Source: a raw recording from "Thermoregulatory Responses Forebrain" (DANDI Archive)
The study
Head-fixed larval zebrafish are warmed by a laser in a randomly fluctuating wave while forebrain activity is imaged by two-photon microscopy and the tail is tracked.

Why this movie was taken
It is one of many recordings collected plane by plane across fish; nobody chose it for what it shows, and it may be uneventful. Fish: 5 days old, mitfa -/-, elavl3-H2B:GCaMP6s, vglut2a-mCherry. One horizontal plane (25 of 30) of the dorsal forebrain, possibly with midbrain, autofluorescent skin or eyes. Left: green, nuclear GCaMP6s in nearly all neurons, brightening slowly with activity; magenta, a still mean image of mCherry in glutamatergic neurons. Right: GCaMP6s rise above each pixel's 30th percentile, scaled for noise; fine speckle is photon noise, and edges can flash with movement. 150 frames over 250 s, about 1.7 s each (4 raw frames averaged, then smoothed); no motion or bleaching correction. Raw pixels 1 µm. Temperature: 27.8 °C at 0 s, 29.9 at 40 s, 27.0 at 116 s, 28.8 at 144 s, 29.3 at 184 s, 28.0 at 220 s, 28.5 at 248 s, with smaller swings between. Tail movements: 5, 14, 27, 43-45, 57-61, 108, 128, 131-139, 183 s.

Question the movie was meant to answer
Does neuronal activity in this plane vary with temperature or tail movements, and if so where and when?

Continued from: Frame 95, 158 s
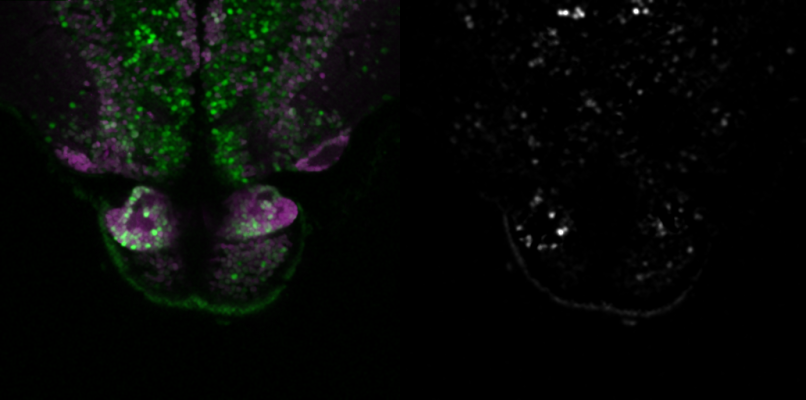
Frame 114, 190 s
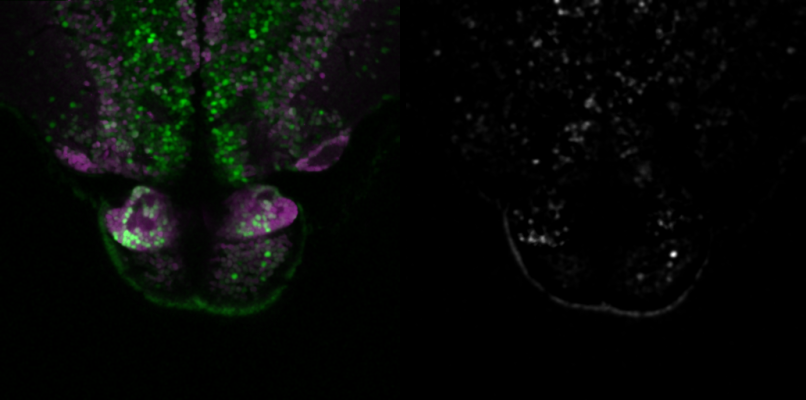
The two hind-edge midbrain groups keep following the cool phases of the temperature record. The left group stays at about half its peak through small dips and rises near 28.2-28.4 °C to about 176 s, while the right one fades earlier. Both are low by about 181 s as the water warms toward 29.3 °C, and both brighten again by 185-190 s as it slips to 29.0 °C, the left more strongly. The 183 s swim could also contribute to that return.

Habenular neurons on both sides become more active together just before the warm peak. A cluster at the left lobe's outer forward edge, bright since 163 s, gains nuclei by 180 s as right-sided cells brighten, and both groups weaken by 190 s. The rise precedes the 183 s swim, so motor drive is unlikely. It coincides with a brief plane shift, marked by the skin rim dimming and returning, so warming-related firing is possible but not shown.

Other midbrain neurons, faintest at 180 s, brighten slightly on both sides by 185 s and partly fade by 190 s. This may be a weak sixth swim-linked volley, far smaller than the earlier ones, with drift contributing.

The left lobe's bright inner nuclei vanish by 163 s as a probable telencephalic neuron close to the right habenula's forward edge appears. It stays bright for most of the interval, but plane shifts in the same frames leave continued firing uncertain.

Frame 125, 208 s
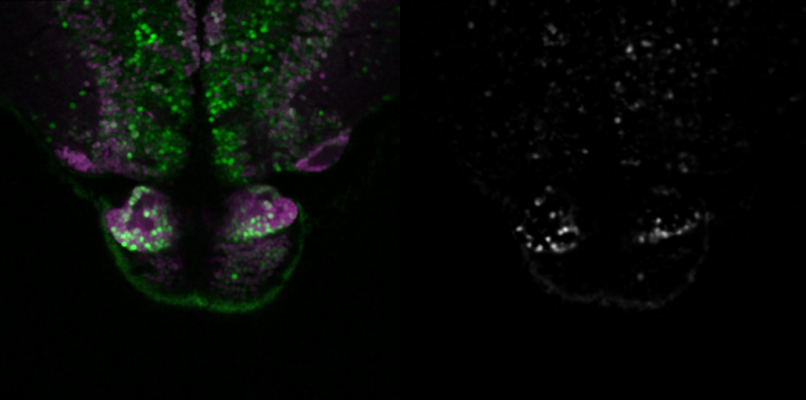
Habenular neurons on both sides look more active as the water warms to a second peak (29.2 °C at 200 s) and then cools to 28.7 °C with no tail movement, but much of this gain probably comes from plane drift. Between 196 and 198 s, H2B:GCaMP6s rises through both lobes as the skin rim and the probable telencephalic neuron at the right habenula's forward edge dim. That neuron is bright again at 201 s, then lost by 208 s as both habenulae brighten more broadly. Slow nuclear calcium should not switch this fast, so its long brightness before this was not good evidence of continued firing.

One inner left habenular nucleus gives better evidence. It more than doubles in about the same place from 201 to 205 s, through a sharpening and then a fading of the skin rim, so its steady rise does not follow the shift. Spontaneous or cooling-related firing is likelier.

The left hind-edge midbrain group, bright at the small 192 s cool dip, falls nearly silent by 200 s as the water rewarms, as expected if cooling drives it. Other midbrain neurons quieten by 198-201 s, including the inner left cluster. Scattered hind nuclei, mainly on the right, strengthen at 205-208 s, but without a swim and without the bilateral surge of earlier volleys.

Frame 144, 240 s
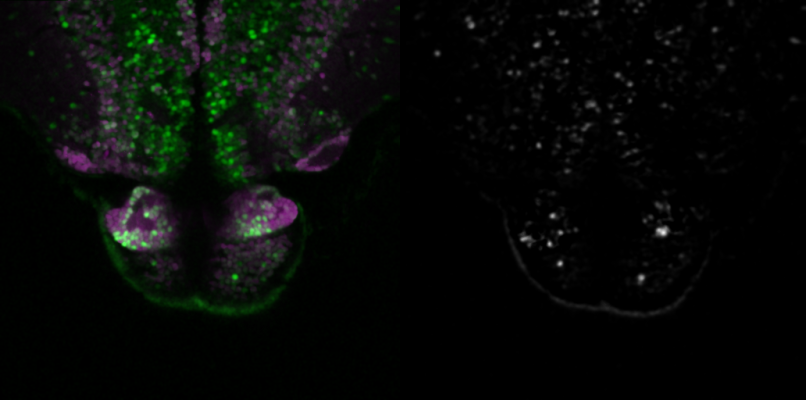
Habenular neurons stay active through a full temperature swing, down to 28.0 °C at 220 s, up to 28.9 °C at 228-232 s and back to 28.4-28.5 °C, with no tail movement, but plane drift strongly affects which cells appear. Broad H2B:GCaMP6s signal with merged forward margins at 208 and 218 s alternates with sparser patterns at 213, 225 and 240 s. A compact right habenular cluster remains in about the same place throughout, so ongoing firing there is plausible, though its strength also varies with the shifts.

The probable telencephalic neuron farther ahead of the right habenula brightens at 212, 222 and 239 s and dims between. Drift contributes, but the cell more than triples while the tissue around it changes by less than 40%, so firing is also likely. Its last two crests fall at the cool points, and the left hind-edge midbrain group flares weakly at the same times, 221 and 239 s, as it did in earlier cool phases.

Other midbrain neurons are quietest around 225-227 s, then brighten modestly on both sides to 232-234 s and remain scattered but active at 240 s. With the last swim at 183 s, warming-related or spontaneous input is possible, so not all shared midbrain activity need accompany swimming. The skin rim shifts over the same seconds, so drift could contribute, and one rise cannot establish a thermal response.

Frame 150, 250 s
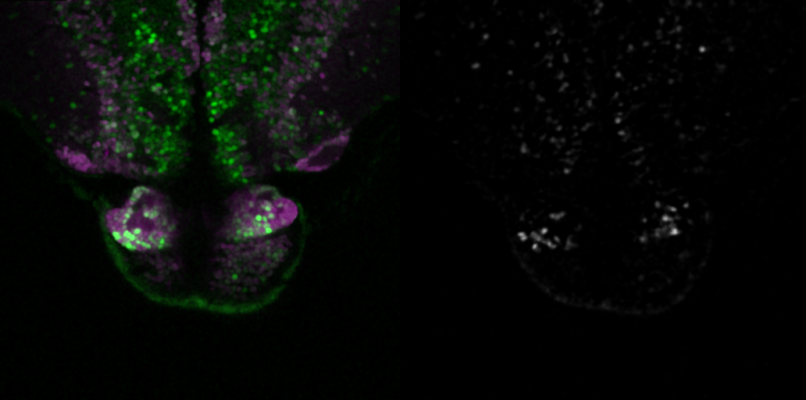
Habenular neurons end the recording active on both sides as the water warms briefly to 28.9 °C at 244 s and cools again to 28.5 °C, with no tail movement. Their H2B:GCaMP6s signal spreads along both forward edges from 242 to 245 s, holds at 247 s, then weakens by 250 s. The skin rim shifts over the same frames, so drift probably accounts for much of the spread. In the right lobe, the strongest signal passes from one nucleus to an outer neighbour, so even the compact cluster there does not escape the drift. The probable telencephalic neuron fades in the warm crest.

Midbrain neurons mostly quieten by 250 s. Small groups nearer the habenulae brighten on both sides at 243-245 s and fade within seconds, through brief firing or the same shift. The left hind-edge group, bright near 239 s, falls silent as the water warms.

Across the recording, bilateral midbrain volleys accompanied most of the swims after 20 s, but not the first two. Habenular activity followed swimming more weakly. Paired hind-edge neurons brightened in one cool phase after another from about 65 s and are the best candidates here for a thermal response, although image shifts that themselves follow temperature prevent a firm conclusion.

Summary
Three kinds of neuron, identified by layout and marker, behave differently as the fish is warmed. Most midbrain and dorsal diencephalic neurons stay sparse and then brighten in both hemispheres around swims: near 29, 45-47, 57-62, 109-111 and 131-139 s, with a weak, drift-confounded rise at 185 s. H2B:GCaMP6s climbs or holds through the longer movements, then falls within seconds, as expected if motor- or arousal-related input ends and nuclear calcium clears. The 14 s swim brought no volley, the 5 s swim coincided with only a few active nuclei near the midline, and a modest rise peaked at 232-234 s without a swim.

Two small hind-edge groups, one on each side of the midline, instead brighten while the temperature falls or reaches a low: near 70, 84, 116, 157 and 192 s, and weakly, mainly on the left, at 221 and 239 s.

Habenular neurons stay active throughout, with the strongest cells changing, in keeping with ongoing habenular firing in resting larvae (PMC9450562). Back-and-forth plane drift follows much of their apparent rise and fall, so many single-cell histories are unsafe.

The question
The movie answers partly. Midbrain activity varies with tail movement: after allowing for drift, its average follows the swims on both sides (correlation about 0.8), and 28% of 267 active nuclei do so, against 2% for shifted swim times. The habenulae follow more weakly. The best evidence is 133-138 s, when nuclei brighten largely in place while the temperature is almost flat. The link is incomplete, because the first swims fail, and movement can displace tissue. In another larva imaged at the same depth, the tissue behind the habenulae also brightened strongly around 120 and 210 s swims.

Volleys occur during warming (27, 57-61 s), near-flat temperature (131 s) and rapid cooling (108 s), so heat level or direction does not explain them. A temperature response is likely but unproved in the hind-edge groups, and perhaps in one probable telencephalic neuron. Their timing fits the recorded temperature better than most shifted or borrowed temperature traces. However, the whole image shifts by under 1 µm with temperature, here and in three other fish, and removing that shift leaves the fit inconclusive. Habenular gains near 148 and 180 s coincide with plane shifts and are not established as thermal.

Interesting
1. Midbrain neurons answer only some swims. They may follow bout vigour, duration or arousal rather than movement itself. I am moderately confident in the selectivity, less in its cause. Regressing motion-corrected activity on bout strength and duration, with fictive swimming in paralysed fish, would test this without movement-induced displacement.

2. The paired hind-edge groups brighten in one cool phase after another from about 65 s, several-fold and in place, usually without a swim. They do not report absolute temperature, being active near 29 °C at some times and largely quiet at 28 °C at others, so they may signal cooling relative to the recent past. Confidence is moderate for the recurrence, lower for cooling as the cause. Repeating identical temperature waveforms with volumetric imaging, and with a static fluorophore to measure thermal shifts, would decide.

3. Image position itself follows temperature, probably through thermal expansion of tissue, gel or water. Confidence is high for the correlation. Any habenular or telencephalic cell that appears temperature-tuned near a tissue edge should be checked against the red marker in the same frames.

